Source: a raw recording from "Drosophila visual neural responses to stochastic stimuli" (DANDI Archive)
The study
The authors image neurons of the motion-detection circuit in the optic lobe of living Drosophila by two-photon microscopy while the flies view visual stimuli. They alter ion channel expression in single cell types to ask how the timing of excitatory and inhibitory inputs relates to the speed tuning of motion detection. Mi1 is an excitatory medulla input to the direction-selective T4 cells, which respond to light edges.

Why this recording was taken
It is one of many in the collection, from a female control fly with no manipulation listed (Mi1_GC6f), for comparison with flies whose Mi1 channels or receptors were altered. One grey panel shows GCaMP6f in Mi1 (brighter when calcium rises; excitation 930 nm). The clip is an excerpt, raw frames 4109-4888 of 10105, 4 averaged per frame: 195 frames, 0 to 59.69 s at the stated 13 Hz (the series header says 3 Hz, taken as an error). It has 1 px smoothing, fixed contrast and 2x enlargement; stored frames appear already motion-corrected, and bleaching is not corrected. Scale, orientation and the stimulus during this clip are not recorded. Horizontal stripes or uniform flicker are probably stray stimulus light. It was not chosen for its content and may be uneventful.

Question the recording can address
Does Mi1 fluorescence change over the minute, and if so where, when and how strongly?

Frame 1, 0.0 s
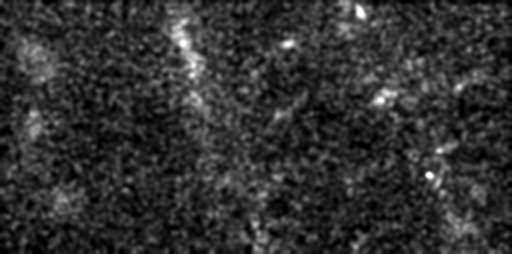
Mi1 neurons carry the ON signal of fly motion vision, and here most of their GCaMP6f is dim, as expected for a fast calcium sensor in cells near resting calcium. In other work, each medulla column holds one Mi1, with input arbors in M1 and M5 and output in M9-10. Light reduces glutamate release from the lamina cell L1; the sign inversion that makes Mi1 an ON cell needs GluClα, but not in Mi1 alone, and GABA receptors contribute (PMC6845231). Mi1 then depolarises and its cholinergic terminals excite the centre of T4 dendrites (PMC8891015). T4 compares this with differently timed inputs from neighbouring columns, so Mi1 kinetics help set speed tuning.

The labelled arbors form two bands, one long and beaded, the other a row of clumps with one compact bright spot and one bright arbor. Short segments of thin neurites lie between them. Another control fly imaged the same way shows two such bands crossed by regularly spaced thin neurites, so each band is probably a medulla layer where arbors of neighbouring Mi1 cells line up, and the thin processes are the neurites joining layers. Broad patches beyond the beaded band could be other arbors or cell bodies; layers cannot be assigned without orientation. Photon noise breaks every process into grains, so bright puncta in a single sample are evidence neither of varicosities nor of activity.

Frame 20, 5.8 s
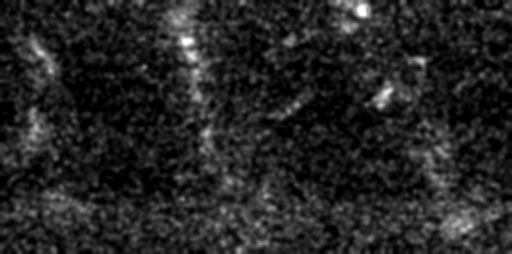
Mi1 calcium shows no sustained rise or fall over these six seconds, but the labelled cells do not hold perfectly still in brightness. Fluorescence of both bands and the thin neurites rises together to about 13-14% above average at 2.8-3.4 s and is about 11% below it at 5.2 s, where photon noise alone would give about 2%. If this is calcium, Mi1 cells across several columns changed together, as they would to a change over a large part of the visual field. A fluctuation in excitation would also brighten every labelled process by a similar fraction, so the cause is open.

The sharp puncta in the lower arbor at 0.0 s are already gone by 0.3 s while the arbor's total signal stays level, so they were probably photon noise rather than calcium. The slender neurite between the bands, which looks crisp at 5.8 s, is present throughout when the interval is averaged. The darker surroundings at 5.8 s reflect less stray light, not falling calcium.

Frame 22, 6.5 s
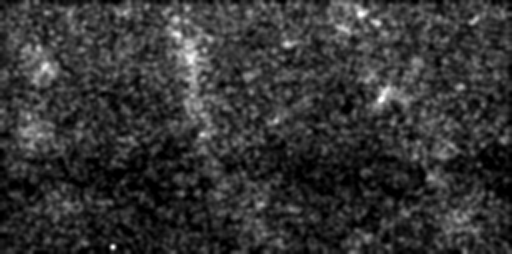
Mi1 calcium shows no response over these 0.7 s. Signal averaged over all labelled processes goes from about 3% above average to 5-6% below, well within its usual wandering, and the upper beaded band falls only from about 6% above to 6% below.

The band looks like beads at 5.8 s, a smooth strand at 6.2 s and a broader, fainter strip at 6.5 s, but a motionless set of processes sampled with this few photons is redrawn just as much from sample to sample. Its sharpness does not change beyond that noise, so there is no evidence that the brain moved through the optical plane. The thin neurite between the bands is only about a third of the band's brightness above background, so it drops into the noise easily as haze rises.

That rise between processes, interrupted by a dark band, crosses labelled and unlabelled tissue alike and is probably stray stimulus light. The added light also adds noise, which explains much of the poorer definition at 6.5 s without any fall in calcium.

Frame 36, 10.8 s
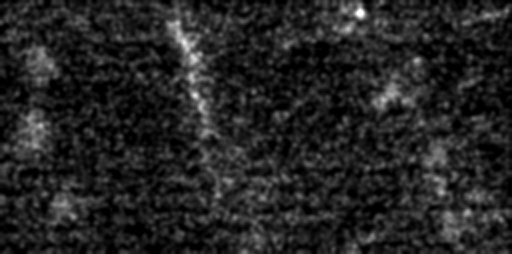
Mi1 calcium again shows no sustained rise or fall. The small fluctuation common to all labelled processes continues, about 9% above average at 7.1 s and 11% below at 8.9 s, with no lasting shift in level. Such brief, balanced swings could be weak responses shared by many columns, or unsteady excitation.

The thin neurite between the bands measures about 50% above its mean at 10.2 s and 28% below at 10.8 s. Because it is so dim, photon noise alone scatters single samples by about 21%, so its brightening and dimming need neither a calcium transient nor a focus shift. Averaged over the interval it runs unbroken in the same place, as a stable neurite joining two layers should.

The compact spot at the end of the second band is only 11% below its mean at 10.8 s, about one standard deviation, and the bright arbor about 14% below. The second band's arbors therefore keep their signal overall, although single samples draw them as a spot, a line or a diffuse patch.

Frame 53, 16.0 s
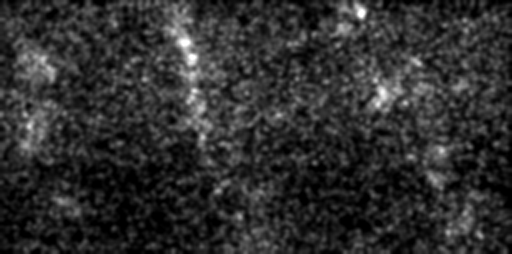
Mi1 calcium may have been slightly higher in the bright arbor, but the change is small. Its core averages about 8% above its usual level from 12.6 to 15.1 s, peaking near 13% at 13.5 s, where one sample scatters by about 10%. Part of this is shared: all labelled processes lift together to about 13% above average at 12.9 s, after dipping 9% at 12.3 s. What remains specific to the arbor, about 6%, is too little to call a response, particularly in one of many processes watched over many seconds.

The arbor's passage from zigzag to compact to diffuse is photon noise on one fixed branched shape: averaged over the interval, its core and loop are both present, as is every thin neurite between the bands. Calcium can change in a fixed arbor, so stable structure does not exclude a weak local event.

The raised background at 16.0 s spans unlabelled tissue too, which suggests stray light; shared Mi1 fluorescence is then only about 3% above average.

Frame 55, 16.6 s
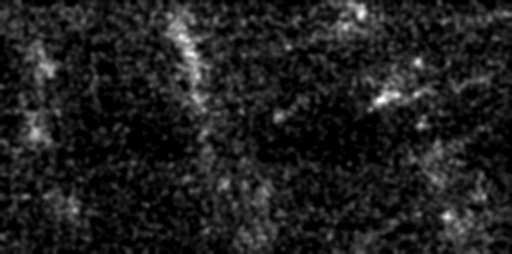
Mi1 calcium shows no response over this 0.6 s; signal common to all labelled processes stays between about 2% below and 6% above average. The beaded band's upper beads appear to merge into a smoother strand, but the band's total does not fall, so calcium probably did not drop there.

A thin, broken process reaching beyond the bright arbor stands out at 16.6 s because the background is dark, not because it has just come into play. It is one of the evenly spaced thin neurites that cross the second band, and is present but buried in noise in brighter samples. In other work Mi1 neurites run straight along their column from layer to layer, which fits these parallel, regularly spaced lines.

The short segment that appears only at 16.3 s is within the scatter expected of so dim a neurite. The compact spot softens slightly at 16.6 s, again within noise. The darker background spans unlabelled tissue and reflects less stray light.

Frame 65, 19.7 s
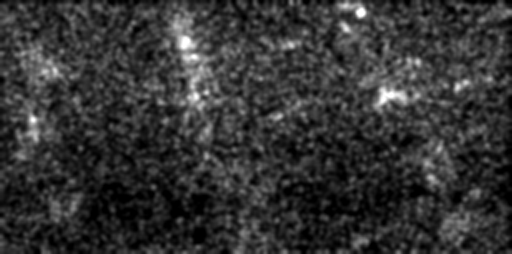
Mi1 calcium still shows no large response. The common signal of all labelled processes wavers from about 5% above average at 17.2 s to 7% below at 17.5 s and 7% above at 19.4 s. The beaded band dims and brightens with this, and the bright arbor, though it looks weak at 17.2-18.2 s, averages no change.

Beads recur at fixed places along the band. Single samples are too noisy to show which is real, since a bead that stands out at 17.2 s, 18.2 s or 19.7 s may be grain, but averaging the interval leaves the same bright knots in place. They are probably the arbors, or the varicosities within them, of Mi1 cells in neighbouring columns lined up in one layer.

The thin neurite crossing beyond the bright arbor and the one between the bands likewise fade and return only in single samples. Mi1 cells in separate columns could respond at different times to a patterned stimulus, but no local change here exceeds photon noise.

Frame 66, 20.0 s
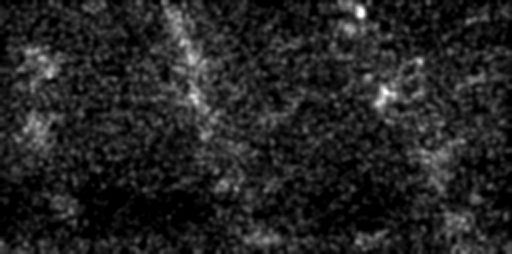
Mi1 calcium shows no clear response; within one sample (0.3 s) the signal shared by all labelled processes falls from about 3% above average to 4% below. The upper beaded band goes from about 1% above its mean to 10% below. That is little more than one standard deviation for a single sample, so the loss of its uppermost bead need not mean that calcium fell.

The band's change from a row of knots to a dimmer, slanted strand, and the bright arbor's from a wide streak to a core with a faint loop, are of the size photon noise produces on motionless processes. Both are drawn by a few hundred noisy picture elements, and each sample picks out a different subset. Sharp detail across the field is no weaker than before, which argues against the layers having left the optical plane. The compact spot stays bright, as does the bright arbor as a whole, so any fall in Mi1 calcium was small and not shared by all columns.

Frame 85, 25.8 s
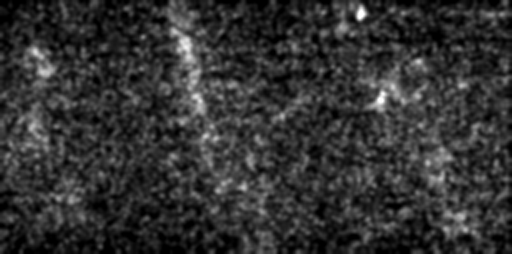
Mi1 calcium shows no sustained change over these six seconds, but small common swings continue: all labelled processes together are about 9% below average at 20.3 s, 8% above at 21.2 s and 13% below at 22.2 s. The bands move in step, as they would if many columns saw the same change in light, but unsteady excitation would do the same. The stray light in the tissue, the only hint of what the display was doing, does not predict these swings.

The brightest stretch of the beaded band seems to move among its knots from 22.8 to 25.8 s. No group of knots departs from the rest by more than photon noise, so this is not evidence of a signal travelling along the layer or of calcium entering single varicosities.

The bright arbor's core, arch and loop are all present when the interval is averaged, so it is one branched arbor held in a constant plane. The compact spot's weakening at 24.0 s is only about 5%, within noise.

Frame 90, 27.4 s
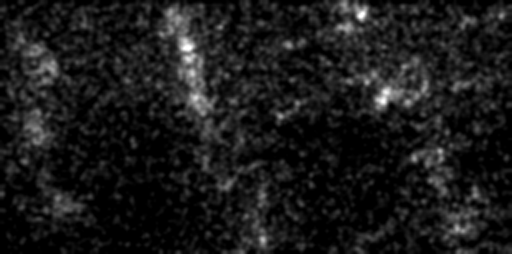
Mi1 calcium shows no lasting change; shared signal stays within about 6% of average. This interval says more about how the labelled processes connect. From the compact spot at the end of the second band, a thin process runs back toward the beaded band, clearest at 26.8 s and continuous when these samples are averaged. It lies parallel to the other thin neurites between the bands, so it is probably the neurite of one Mi1 crossing between two layers, and the spot is an arbor or varicosity where that neurite meets the second band.

The beaded band appears as dots at 26.8 s, a smooth strand at 27.1 s and a shorter strip at 27.4 s, yet its total stays near average and the knots keep their places. Photon noise explains this; no movement or calcium change is needed.

The bright arbor's loop and several faint neurites stand out at 27.4 s because the stray light is then at its lowest so far and its noise with it, so their visibility does not mean calcium rose.

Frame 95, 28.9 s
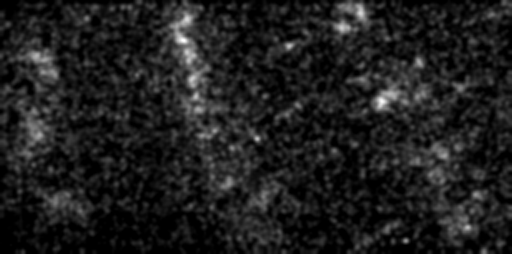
Mi1 calcium shows no lasting change, even while the background light fluctuates strongly. The haze rises over labelled and unlabelled tissue alike at 27.7 and 28.3 s and is low again by 28.9 s, while the shared Mi1 signal slips only from about 3% above average to 5% below. If the haze is stray display light, the screen was probably changing without driving these columns together. That does not show the cells were unresponsive, because each sees only a small part of the display.

The beaded band's changing sharpness, and the loop and tip of the bright arbor that come and go, follow the noise that the haze adds. Averaged over this interval the band, core, loop and thin neurites are all in place.

The compact spot looks softer at 28.9 s, but its signal is only about 10% below its mean, one standard deviation for a single sample, so neither local calcium decline nor a focus shift needs to be invoked. Its neighbour in the same band is a separate, fixed part of the layer.

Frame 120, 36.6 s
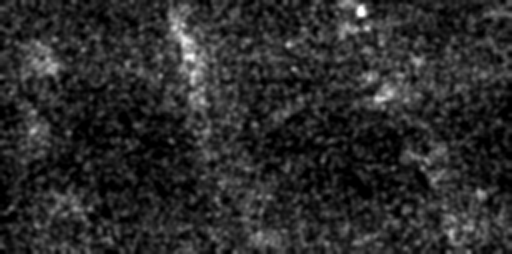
Mi1 fluorescence again swings a little as a whole: all labelled processes rise together to about 13% above average at 30.2 s, fall to 9-10% below at 31.4-31.7 s and 13% below at 36.0 s, with no net change. These swings exceed photon noise and involve both bands, so they could be weak calcium signals common to many columns. Their similar fraction in bands, thin neurites and patches would also suit unsteady excitation.

The compact spot is not a local candidate. It averages only about 1% above its usual level from 32.6 to 36.6 s, and its weaker look at 31.4 s is an 11% dip in a sample that scatters by 11%. Its lasting brightness reflects dense sensor, thick processes or steady calcium, not a response.

The beaded band's long, thin, crisp and broad appearances average to no change, as do those of the bright arbor and the thin neurite beyond it. The branches that seem to emerge in the lower arbor at 36.6 s are present throughout the interval once samples are averaged.

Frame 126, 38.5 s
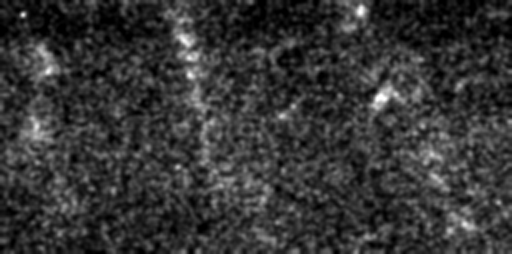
Mi1 calcium shows no lasting change over these two seconds. Shared signal is about 5% above average at 37.5-37.8 s, drops to 10% below at 38.2 s and is back to average at 38.5 s, so the dip of the bright arbor at 38.2 s is partly common to all labelled processes. Dips this brief may be small calcium falls across many columns or a moment of weaker excitation.

The largest local value belongs to the thin neurite between the bands, about 53% above its mean at 37.5 s. Single samples of so dim a process scatter by about 21%, and over the interval it averages only 2% above normal. An excursion of this size is expected somewhere among so many processes and samples, so it is weak evidence for a calcium transient in one Mi1 neurite.

The band's three separate beads at 38.5 s are not a new arrangement: averaging leaves the usual row of knots. The compact spot stays bright, which fits dense sensor or steady calcium.

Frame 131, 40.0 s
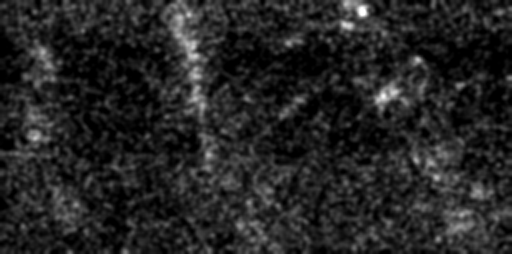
Mi1 fluorescence rises briefly in all the labelled processes, one of the clearest joint lifts so far. From 38.8 to 39.4 s the shared signal holds about 12% above average for three samples and falls to 3-5% below by 39.7-40.0 s. The beaded band is about 7-17% up along its length, the bright arbor about 10%, the compact spot about 16%, and the lower arbor and the broad patches 8-9%.

This is what a small calcium rise in Mi1 cells of many columns would look like, as a large-field change in light might cause through the L1 pathway, and GCaMP6f is fast enough to follow it. Stray light is subtracted and lower than at 38.5 s in two of the three samples, so it is unlikely to be the cause. However, every labelled structure lifts by a broadly similar fraction, as stronger excitation would also produce, and without the stimulus record the two cannot be told apart.

The band's filling in from beads to a strand, and the loop's bright tip at 39.4 s, add little: both are close to what noise gives in single samples, and the processes keep their places.

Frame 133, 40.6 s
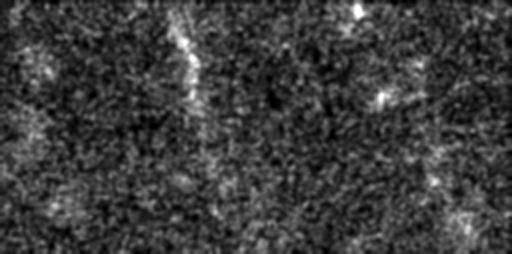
Mi1 calcium shows no response over this 0.6 s, and the joint lift of the previous second is not repeated: shared signal is at average at 40.3 s and only about 2% above at 40.6 s. The beaded band's upper knots look brighter by 40.6 s mainly because stray light has risen over labelled and unlabelled tissue alike. With that light subtracted, the lower stretch of the band is if anything slightly above its mean, so its apparent loss into the haze is a loss of contrast rather than of calcium.

The thin neurite between the bands disappears for the same reason, since extra light brings extra photon noise and so weak a process is the first to be hidden. The bright arbor's hook and its return to a compact core, and the faint arc of the neurite beyond it, likewise lie within noise. The compact spot stays bright, against any general fall in Mi1 calcium.

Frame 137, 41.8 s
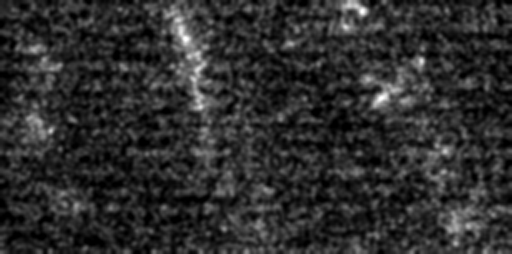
Mi1 fluorescence makes another small joint rise, about 5% above average at 40.9 s and 10% at 41.2 s, ending by 41.5 s. It is shorter and weaker than the lift at 38.8-39.4 s, and like it involves processes on both sides of the field, so weak calcium entry common to many columns and unsteady excitation both remain possible.

The lower stretch of the beaded band becomes easier to see as the haze falls, so its loss at 40.6 s was masking by stray light. The band's change from beads to a broader strip and a narrower strand does not add a separate event; averaged over this interval its knots are in their usual places.

The compact spot and its neighbour, which together look like a small arch at 41.8 s, are neighbouring parts of the second band and do not merge or separate. The bright arbor's succession of streak, spot and branches is photon noise on one fixed shape.

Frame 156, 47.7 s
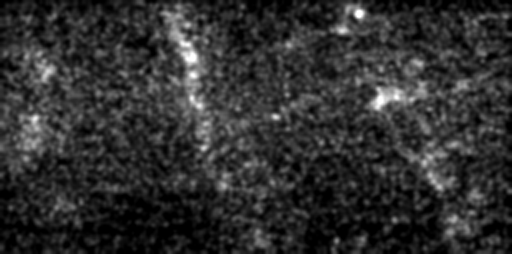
Mi1 fluorescence shows two small joint rises in this interval. All labelled processes are about 7-8% below average at 42.8-43.7 s, then 8-11% above for three samples at 44.3-44.9 s. At 47.7 s shared signal again reaches about 10% above average. The slower rise at 44.3-44.9 s lasts about a second, which suits a weak calcium signal common to many columns, though unsteady excitation could do the same.

At 47.7 s the change is less even. The bright arbor is about 26% and the lower arbor about 28% above their means, the upper and lower beaded band 11-22%, but the compact spot and the middle of the band are almost unchanged. A local Mi1 response in the second band is therefore possible, but one sample of each arbor scatters by about 10%, and haze adds noise here.

The thin line from the bright arbor to the lower arbor is part of the second band itself, present in the averaged interval: these are probably arbors of neighbouring Mi1 cells lined up in one layer.

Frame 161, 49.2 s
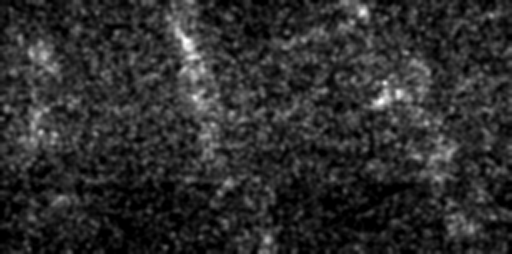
Mi1 fluorescence does not hold the rise of 47.7 s. Shared signal is back near average at 48.0 s, about 7% below at 48.3 s and 8% below at 49.2 s. The bright arbor falls from about 26% to 5% above its mean within 0.3 s although haze still covers it, so falling stray light cannot explain the loss. A brief calcium signal in that arbor is possible with GCaMP6f, but a single-sample excursion that ends at once is also what photon noise gives.

The beaded band then looks broad, thin and broad again from 48.3 to 48.9 s without a matching change in its total or in the sharpness of other processes, so it has not left the optical plane. The short strand near its lower end at 48.9 s is part of a fainter looped arbor that averaging reveals there.

The compact spot is about 18% below its mean at 49.2 s. Half of this is shared with all the other processes and the rest is within noise, so it does not show a local calcium fall.

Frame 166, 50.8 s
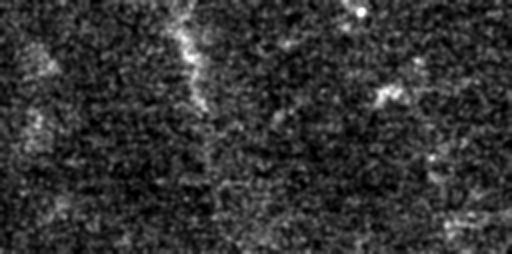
Mi1 fluorescence dips as a whole and recovers. Shared signal is about 7% below average at 49.5 s, 14% below at 49.8 s, 11% below at 50.2 s and 7% below at 50.5 s, then near average at 50.8 s. This is the deepest and one of the longest joint dips so far, and it is shared by the beaded band, the bright arbor and the broad patches. A weak fall in calcium across many columns, as a large-field dimming might cause, would look like this; a second of weaker excitation would too.

The upper band and bright arbor therefore end brighter because they recover from the dip, not because they rise above their usual level. Their changes of outline, from strand to kinked line and from streak to hook and arch, are what photon noise draws on fixed processes, made worse while the signal is low.

The compact spot recovers early and averages about 2% above normal, so the dip is not identical everywhere. The swings in brightness between processes involve mostly unlabelled tissue and are probably stray light.

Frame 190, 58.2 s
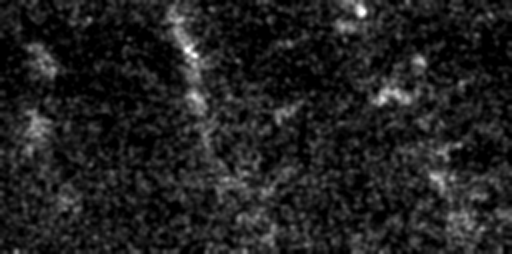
Mi1 calcium shows no sustained change over these seven seconds, but the joint fluctuation continues: about 8% above average at 52.0 s, 13% below at 53.2 s and 13% below at 56.3 s. Both bands and the thin neurites take part, so the beaded band's dimmer look at 53.2 s is largely this shared dip. It may be weak calcium or uneven excitation; the average level over the interval is only a few per cent below the earlier one, which slight bleaching could explain.

The band's two bright knots at 58.2 s and the clearer lower stretch come as the background darkens and its noise falls; the band's total is then near average, so calcium need not have risen.

The bright arbor keeps its core and loop throughout when samples are averaged. The spot seen at 52.0 s in one of the broad patches beyond the beaded band lasts too briefly to call a response. The compact spot is about 23% below its mean at 55.7 s, two standard deviations for one sample among many, and it recovers, arguing against a lasting calcium fall.

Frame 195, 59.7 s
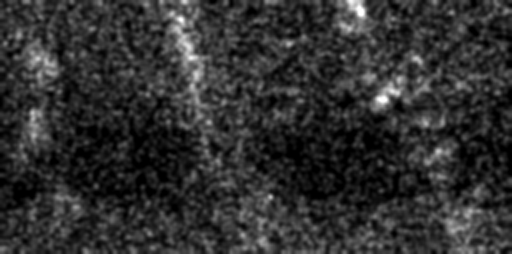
Mi1 calcium ends the minute with no lasting change. A last small joint rise takes all labelled processes from about 8% below average at 58.5 s to 5% above at 59.1 s and 11% above at 59.4 s, falling to 5% by 59.7 s. The upper beaded band leads it, about 17% above its mean over 59.1-59.4 s, while its middle is unchanged. A brief, weak calcium signal could do this, but single-sample noise in each stretch is about 8% and unsteady excitation is not excluded.

The thin neurite between the bands is at its mean at 59.1 s and about 21% below at 59.7 s, one standard deviation, so its changes from dot to line reflect noise and haze. The bright arbor's core and the compact spot persist.

Over the minute, this control fly's Mi1 processes keep their places and their sharpness. They show weak fluctuations shared across columns, about 5% in typical size and at most about 14%, and no large response. In another control fly, repeated Mi1 responses reached roughly 1.4 to 2.5 times baseline above rest. Without the stimulus record, unresponsiveness cannot be concluded.

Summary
Mi1 neurons carry the ON signal to T4 cells. In other work, L1 glutamate acting with GluClα and GABA receptors across the circuit creates the ON response (PMC6845231), and cholinergic Mi1 terminals excite T4 dendrites (PMC8891015). GCaMP6f reports Mi1 calcium here without manipulation.

Over the minute, Mi1 processes kept one fixed layout: a beaded band and a second band holding the compact spot and bright arbor, crossed by evenly spaced thin neurites. The bands are probably medulla layers where arbors of neighbouring columns line up. The tissue swayed sideways by less than one original picture element and did not measurably change focus; the shapes that seemed to come and go were photon noise. Fluorescence of all processes fluctuated together by about 5%, with joint rises of 10-14% at 2.8-3.4, 12.9, 30.2, 38.8-39.4, 44.6 and 59.4 s, and dips of 13-14% at 22.2, 36.0, 49.8, 53.2 and 56.3 s. No structure showed a lasting change. Haze over unlabelled tissue was probably stray stimulus light.

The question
Partly answered. Yes, Mi1 fluorescence changes, but weakly: across all labelled processes at once, for roughly 0.3-1 s, by at most about 14%, against about 2% expected from photon noise. Independent halves of the labelled tissue agree (correlation 0.77), so the fluctuation is real; whether it is calcium is not settled, because excitation changes would also affect bands, neurites and patches by similar fractions. It does not follow the stray light. No local event stands out from noise: a doubling in one arbor for one sample would have been plain, a 50% rise lasting 0.9 s borderline, and anything smaller missed. The overall level fell by only about 3%. A second control fly, measured the same way, showed repeated peaks about every 4 s, rising by 120-250% in one band, so large shared responses were absent here. Whether the visual stimulus drove the small fluctuation is not answered without its record.

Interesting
1. The small joint fluctuation could be weak Mi1 calcium shared by many columns, as a low-contrast or large-field stimulus might produce, or unsteady excitation (low confidence in either). Correlating it with the stimulus record, with a calcium-insensitive red marker as reference, would separate them.

2. Knots recur at fixed places along the beaded band and are reproduced between halves of the recording. They are probably arbors or varicosities of neighbouring Mi1 cells (confident of the structure, unsure of identity). A volume scan with single cells labelled would test this and assign the layers.

3. The compact spot stays bright all minute, with no sustained rise. This could be dense sensor, a thick varicosity or raised resting calcium; the first two seem likelier (low to moderate confidence). A ratio to a red marker would distinguish resting calcium from sensor amount.

